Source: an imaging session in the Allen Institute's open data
# Two opposed sets of interneurons in visual cortex, and two moments when they traded places

Sixteen minutes into a visual task, the inhibitory neurons in this mouse's primary visual cortex abruptly shifted about halfway toward their pattern on a blank screen. A quarter of them, mostly near the surface, had been held down since the first grating appeared. Within a few seconds they came back on. A deeper group that had been following every flash lost more than half of its response. Yet the gratings were still flashing, the cortex still registered their orientation, and the mouse went on earning water. The old balance took about three minutes to return. At 35 minutes the cells shifted again, more briefly.

Whether they began in the brain or at the eye, these episodes suggest that the local balance of inhibition can shift a long way while vision carries on. The rest of the session shows what ordinarily drives these cells: the stream of flashes, running, and the small body movements that come before a lick.

## The circuit and the experiment

Cortical inhibition comes from several families of interneuron. Parvalbumin cells inhibit the cell bodies of excitatory neurons. Somatostatin (SST) cells inhibit their dendrites and respond well to large, strong patterns. VIP cells, common in the upper layers, mainly inhibit SST cells and are inhibited by them in return. Layer 1 holds further types, including neurogliaform cells.

In this six-month-old female, the calcium indicator jGCaMP8s was targeted to all inhibitory families. Two-photon imaging followed 844 cell bodies for an hour, at eight depths from 35 to 298 µm, in a column 400 µm wide. No cell appeared to be duplicated between depths. The cells carry no family labels here, so any identity given below is a guess. Activity is expressed as percent change from each cell's baseline fluorescence.

The mouse, head-fixed on a running wheel, was at an early stage of learning to detect changes. A grating appeared for 250 ms every 750 ms, 4,802 times in all. On 233 occasions it turned by a right angle, and a prompt lick earned water. Licking too early postponed the change. Seventeen changes came with free water. About 20 seconds of blank screen preceded and followed the task.

The mouse divided its time about equally between running and standing at the spout. When standing or moving slowly it earned water on 42 of 61 changes, and when running on only 15 of 155. It guessed often, but it did use the stimulus. After a pause in licking of four to six flashes, the slow or standing mouse licked at 83% of changes and 43% of repeats. No pupil or eye measurements were available.

## The flash train holds down a quarter of the interneurons

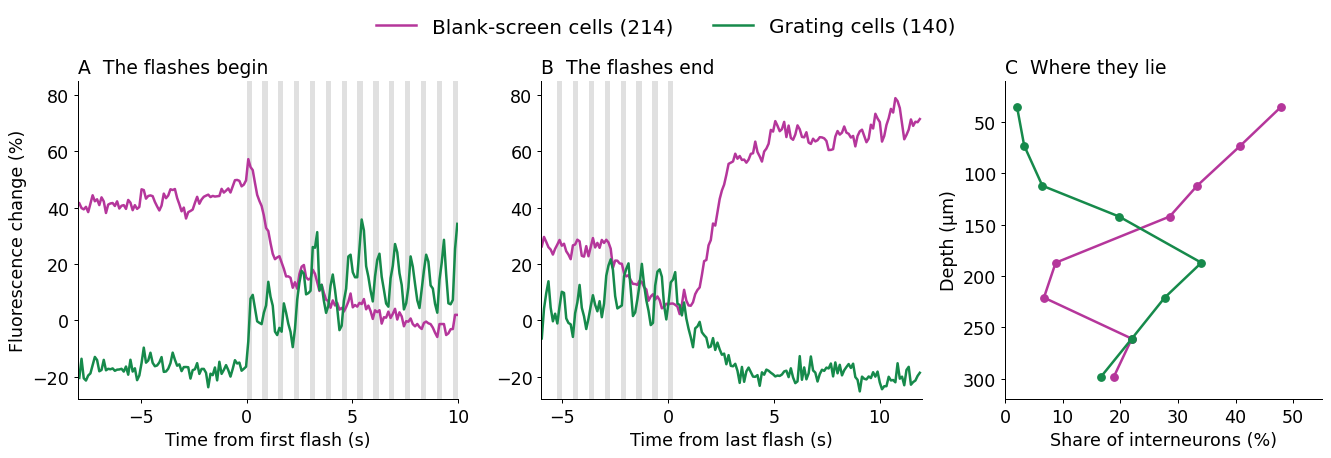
Most interneurons gave at least a small positive response to the average flash (87%, or 64% after stricter removal of background fluorescence). That figure hides a much larger, slower effect, which shows when the flashes (grey bars) start and stop.

A set of 214 cells, 25% of the total, was more active on the blank screen than during the task, by a median of 38 percentage points. I call these blank-screen cells. Another 140 cells, or 17%, did the opposite, by 30 points. I call these grating cells. They are the two ends of a continuum, and the remaining 490 "other cells" lie between them.

The mouse ran through both blank periods, and the comparison is with running during the task, so locomotion does not explain the split. Each cell's preference was similar at the two ends of the hour (correlation 0.70). Ordinary stretches of the task, treated as if they were blank, put almost no cells in either group.

The groups lie at different depths. From 35 to 112 µm, 40% of interneurons were blank-screen cells and 4% were grating cells. At 187 to 221 µm the shares were 8% and 30%. Deeper still, each made up about a fifth.

The suppression outlasted the gaps between flashes. After the last flash, blank-screen cells stayed low for more than a second and were halfway recovered at 2.3 seconds. That timing comes from a single event, during which the mouse also briefly halted, but it would explain why half a second of grey did not release them. The task keeps these cells suppressed almost continuously.

In other work, high-contrast gratings suppress VIP cells and drive SST cells (Millman and colleagues, 2020), and large gratings suppress the related Sncg family (Bugeon and colleagues, 2022). My guess is that grating cells are rich in SST cells, and that they inhibit a mixture of VIP, Sncg and layer 1 cells above them.

Moment-to-moment activity supports this only in part. During running, the two groups fluctuated in opposition (correlation −0.28 after allowing for speed and stimulus, with chance within about ±0.15). That opposition appeared only in the later half of the running. During standing they rose and fell together (+0.20). Shared input can evidently outweigh any inhibition between them.

## Twice, the balance reversed while the gratings continued

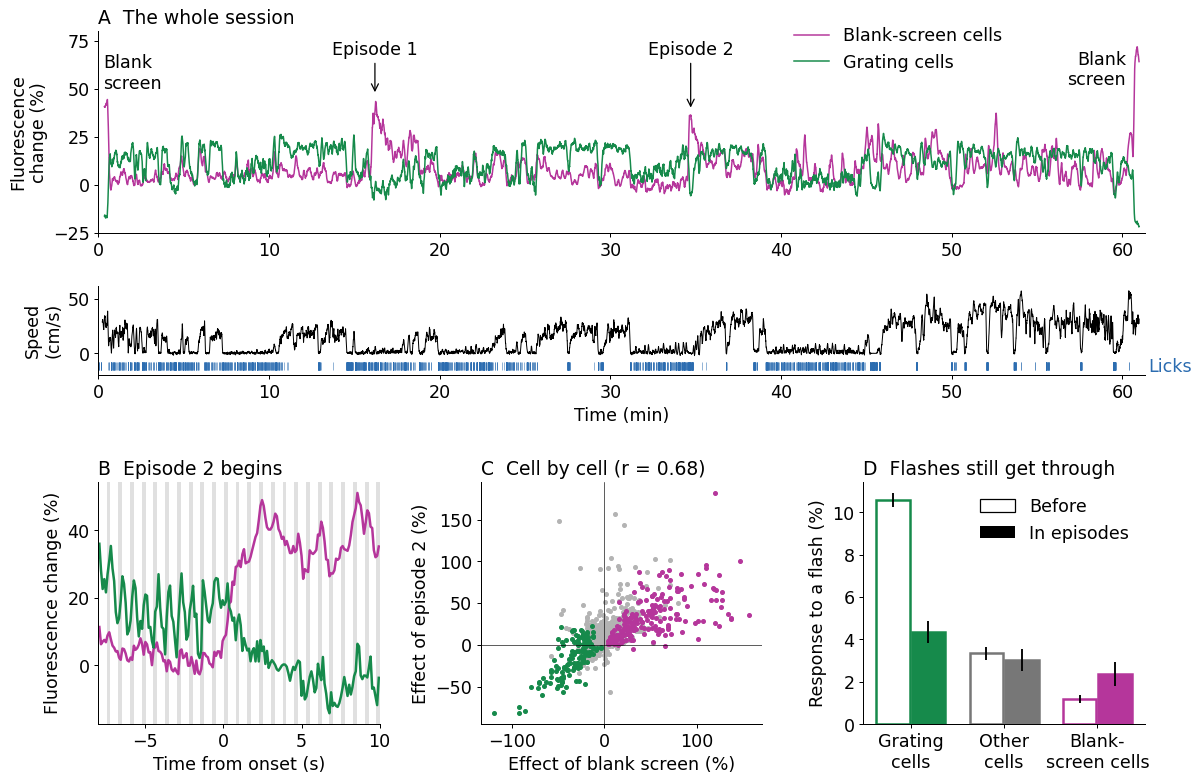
Both episodes began within two to four seconds and faded slowly. Blank-screen cells rose from 5% to 36% in the first and from 1% to 33% in the second. Grating cells fell from 9% and 13% to about −3%, well short of the −20% or so they reached on a blank screen. The reversal stayed strong for about 60 and 20 seconds, and had gone after roughly three minutes and one minute. Six weaker excursions in the same direction, each lasting 3 to 8 seconds, came later in the session.

The groups were defined without reference to these episodes, yet they predicted them well. At least 98% of blank-screen cells rose each time, and about 70% of grating cells fell. Across all 844 cells, the effect of an episode correlated with the effect of a blank screen at 0.58 and 0.68, and the match held at every depth. The likeness was not complete: the other cells also rose, by a median of about 10 points.

Vision was disturbed but not lost. For the first 11 seconds of the first episode, the average flash response vanished in grating cells and other cells alike. Over the two peaks as a whole, the grating cells' response dropped from 10.6% to 4.3%, but the other cells' response hardly changed (3.3% to 3.0%), and that of blank-screen cells doubled (1.2% to 2.4%). The population still gave away the grating's orientation on all 60 flashes at the peaks, 48 of them horizontal. The mouse earned water on four of the six changes during the first episode and its decline. As the second faded, it took to running and earned none.

Prolonged eye closure is therefore unlikely. So is running, because the mouse was nearly stationary before and during both peaks, and the pattern across cells did not resemble that of running (correlations 0.03 and 0.11). A shift of focus would hardly pick out the same intermingled cells that a blank screen does, at all eight depths. The first episode began amid ordinary licking. The second, however, coincided with the session's longest unrewarded bout of spout contacts, 60 in 17 seconds where two was typical. The mouse may have been grooming.

Two explanations remain. A surge of a neuromodulator such as acetylcholine could have excited VIP-like cells, which then suppressed SST-like cells. The sudden onset and slow decay would suit that. Alternatively, a paw, a squint, a tear film or a change in the pupil could have weakened the image on the retina without erasing the pattern. Low contrast is known to favour VIP over SST cells. Without a view of the face, this session cannot decide. In either case, the grating cells were more sensitive to the disturbance than the orientation signal was.

## Running changes which cells are active, and when

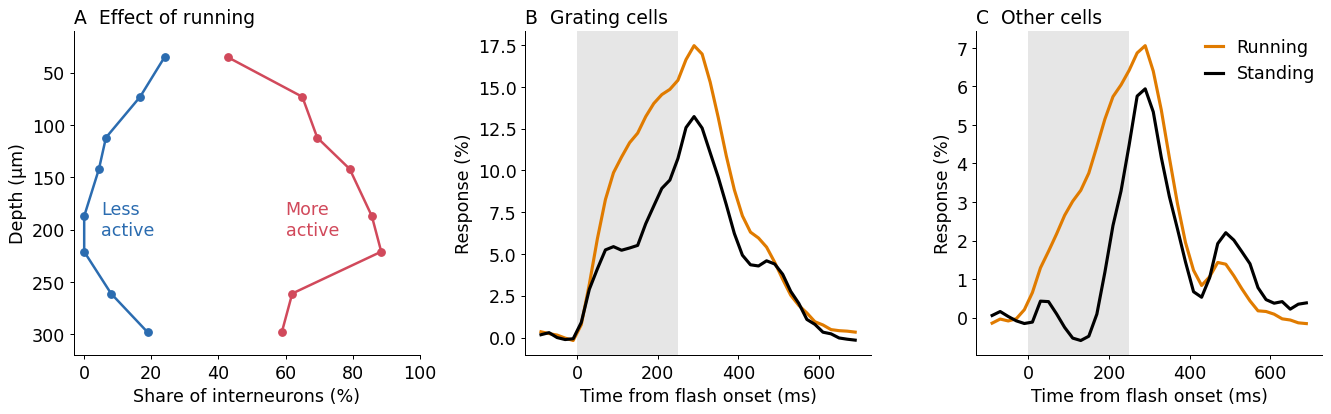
Running raised the average activity of 70% of interneurons and lowered that of 9%. Each cell's effect was stable between the two halves of the session (correlation 0.91). It was only weakly related to the cell's preference for a blank screen (about −0.3), so running and the stimulus divide the population along largely separate lines.

Depth mattered again. At 187 to 221 µm, nearly nine cells in ten were more active during running, and almost none was less active. At 35 µm, in layer 1, 24% were less active. Those superficial decreases were visible in the cells' raw fluorescence. A second cluster of decreases at the greatest depths is less certain, because most of it depended on subtracting the glow of the surrounding tissue.

Among grating cells, 86% were more active during running, against about 40% of blank-screen cells. If the guessed identities are right, that contradicts the simplest account, in which running recruits VIP cells to silence SST cells. It agrees with reports that running boosts SST cells when a visual stimulus is present (Pakan and colleagues, 2016; Dipoppa and colleagues, 2018). In this mouse, however, running also meant largely abandoning the task. The layer 1 cells that preferred standing might really prefer engagement.

Running had a separate effect on timing. The population's response to a flash reached half its peak at about 100 ms during running and about 210 ms during standing. The peak itself came at 290 ms in both states and differed much less in size (7.6% against 6.2%). All these times probably read a few tens of milliseconds early, which leaves the gap intact. Of 404 cells that responded well in both states, 87% reached half their peak earlier during running.

The delay during standing arose from a pause. Most cells gave a small initial response, sank back while the grating was still on the screen, and then surged around the time it disappeared. Between 80 and 180 ms, 507 cells were more than 2 points above their pre-flash level during running, against only 120 during standing. Grating cells responded early in both states, but even they stalled during standing. The pause was deepest when the mouse was completely still and not licking. The timing difference held in both halves of the session and after stricter removal of background fluorescence.

During standing the response had three crests, near 40, 290 and 490 ms. They recall the 5 Hz rhythm that familiar stimuli evoke in mouse visual cortex (Gao and colleagues, 2021). But the first two lie one flash length apart, so they may partly mark the grating's arrival and departure, and the third appeared during running too. The surge did begin before the grating vanished. A plausible mechanism is that the first volley briefly shuts down the resting loop between thalamus and cortex, which then rebounds, whereas running keeps the loop driven.

## Missed changes reach both the cortex and the legs

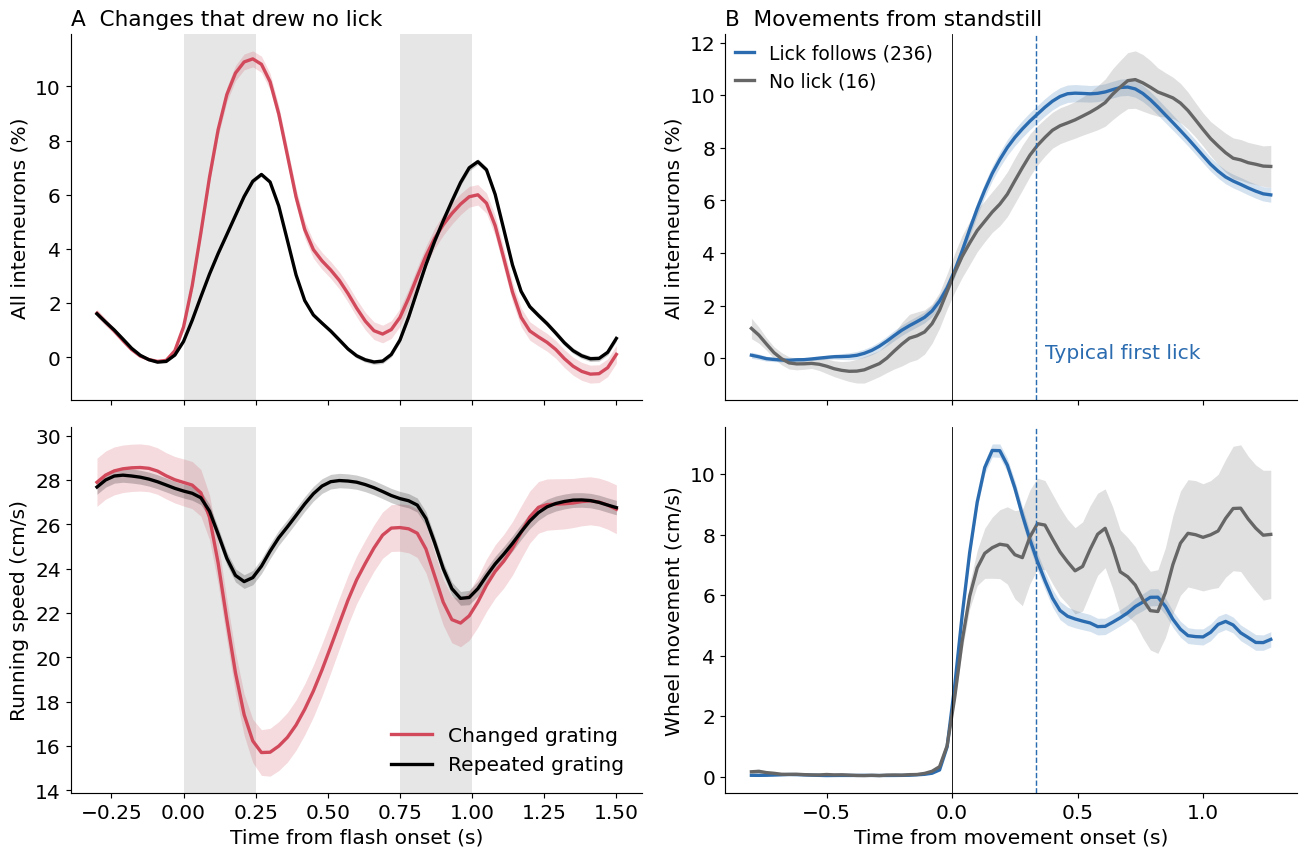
The running mouse let most changes pass, but it had registered them (left panels). On 138 changes with no lick and no water, it braked by an average of 12 cm/s from a speed of 28 cm/s, then ran on. Repeated gratings slowed it by about 5 cm/s. The extra braking began about 130 ms after the change and was present throughout the hour. Counting licks alone would badly underestimate what this animal could see.

On those same changes, the interneurons' response was 1.8 times their response to the same grating when repeated (8.9% against 4.9%). It was reliably larger in 449 cells and smaller in 16. With stricter removal of background fluorescence, 320 cells still showed the increase. By the next flash the excess had gone.

The response of grating cells grew 1.4-fold, while that of the other cells doubled. This mostly reflects the grating cells' larger response to repeats. Both groups gained about 5 points, and cells that answered repeats equally strongly grew by similar factors in either group. The change signal was thus widely shared.

Braking did not produce the extra response. In the third of changes with the least braking, where average speed did not fall at all, the excess was still 3.5 points, compared with 4.7 in the third with the most. The likely mechanism is adaptation: a turned grating recruits rested excitatory cells, and interneurons pool their output. A true surprise signal would look much the same in this task.

## Activity before a lick belongs mostly to body movement

In the last third of a second before an unrewarded bout of licking, 64% of interneurons became more active. This could be taken for a decision signal, but the wheel suggests a plainer cause. The standing mouse jerked the wheel around the start of 99% of such bouts. When it moved from a full standstill and then licked, the wheel led the tongue by a median of 0.34 seconds.

The interneurons followed this earlier movement (right panels above, with the average flash response removed). They began to rise about a quarter of a second before the wheel turned, but three quarters of the rise came afterwards. Sixteen movements that led to no lick produced most of the rise seen in the 236 that did (8.8 against 9.5 points, or about two thirds with a looser definition of standstill), and in the same cells (correlation 0.89).

This pattern across cells only weakly resembled that of sustained running (0.19), so starting to move and continuing to move may engage different inputs. Some of the difference could be mechanical. About a tenth of the cells dimmed around the lick, as they might if the brain shifted slightly.

The population also held a modest hint of what the mouse would do next. Among 328 repeated flashes that found it motionless, about half were followed by a movement. Recent behaviour distinguished those flashes with a score of 0.67, where 0.5 is chance and 1 is perfect. Adding the interneurons' activity before the flash raised the score to 0.75, above any shuffled control. This may reflect readiness to act, or changes of posture and arousal too small to turn the wheel.

## Two expectations that the cells did not meet

Reward is reported to activate most VIP cells across the cortex early in learning a hearing task (Szadai and colleagues, 2022). The blank-screen cells, the best VIP candidates here, showed almost none of this. In the first second after 34 rewards earned while standing, they rose by 4.4 points, against 4.5 after unrewarded licking. Only 4 of the 214 were reliably more active with water. The 59 cells in the whole population that did prefer water lay deeper, at a median of 221 µm, though the rewarded mouse had also just seen a change and moved more.

A few seconds into drinking, 52% of all interneurons were less active than after a fruitless lick, probably in part because the drinking mouse had stopped making fresh attempts. Perhaps the continuing flashes keep VIP cells too suppressed to answer reward. It is also possible that many blank-screen cells are not VIP cells, which counts against the identity I have proposed.

The second expectation was that interneurons, which pool many inputs, would ignore the fine layout of a grating. Their orientation preferences were indeed weak. Although 36% had a reliable preference, a typical responsive cell answered one orientation only about a quarter more strongly than the other. Together they still identified orientation on 99% of held-out flashes.

But each orientation came in two versions, rotated by 180 degrees, which presumably differ only in where the light and dark bars fall. As many cells distinguished the two horizontal versions (316) as distinguished horizontal from vertical (304), and the population told them apart on 99.8% of flashes. Only 36 cells distinguished the two vertical versions, with 74% accuracy for the population.

Many of these interneurons therefore appear to retain information about bar position, presumably inherited from inputs that view one small patch of the screen. The asymmetry may depend on where the bar edges fell in that patch. Sideways eye movements could also scramble the position of vertical bars, although responses to vertical gratings were no more variable from one stretch to the next. Apparent orientation preferences in this task may partly be preferences for a light or dark bar in a particular place.

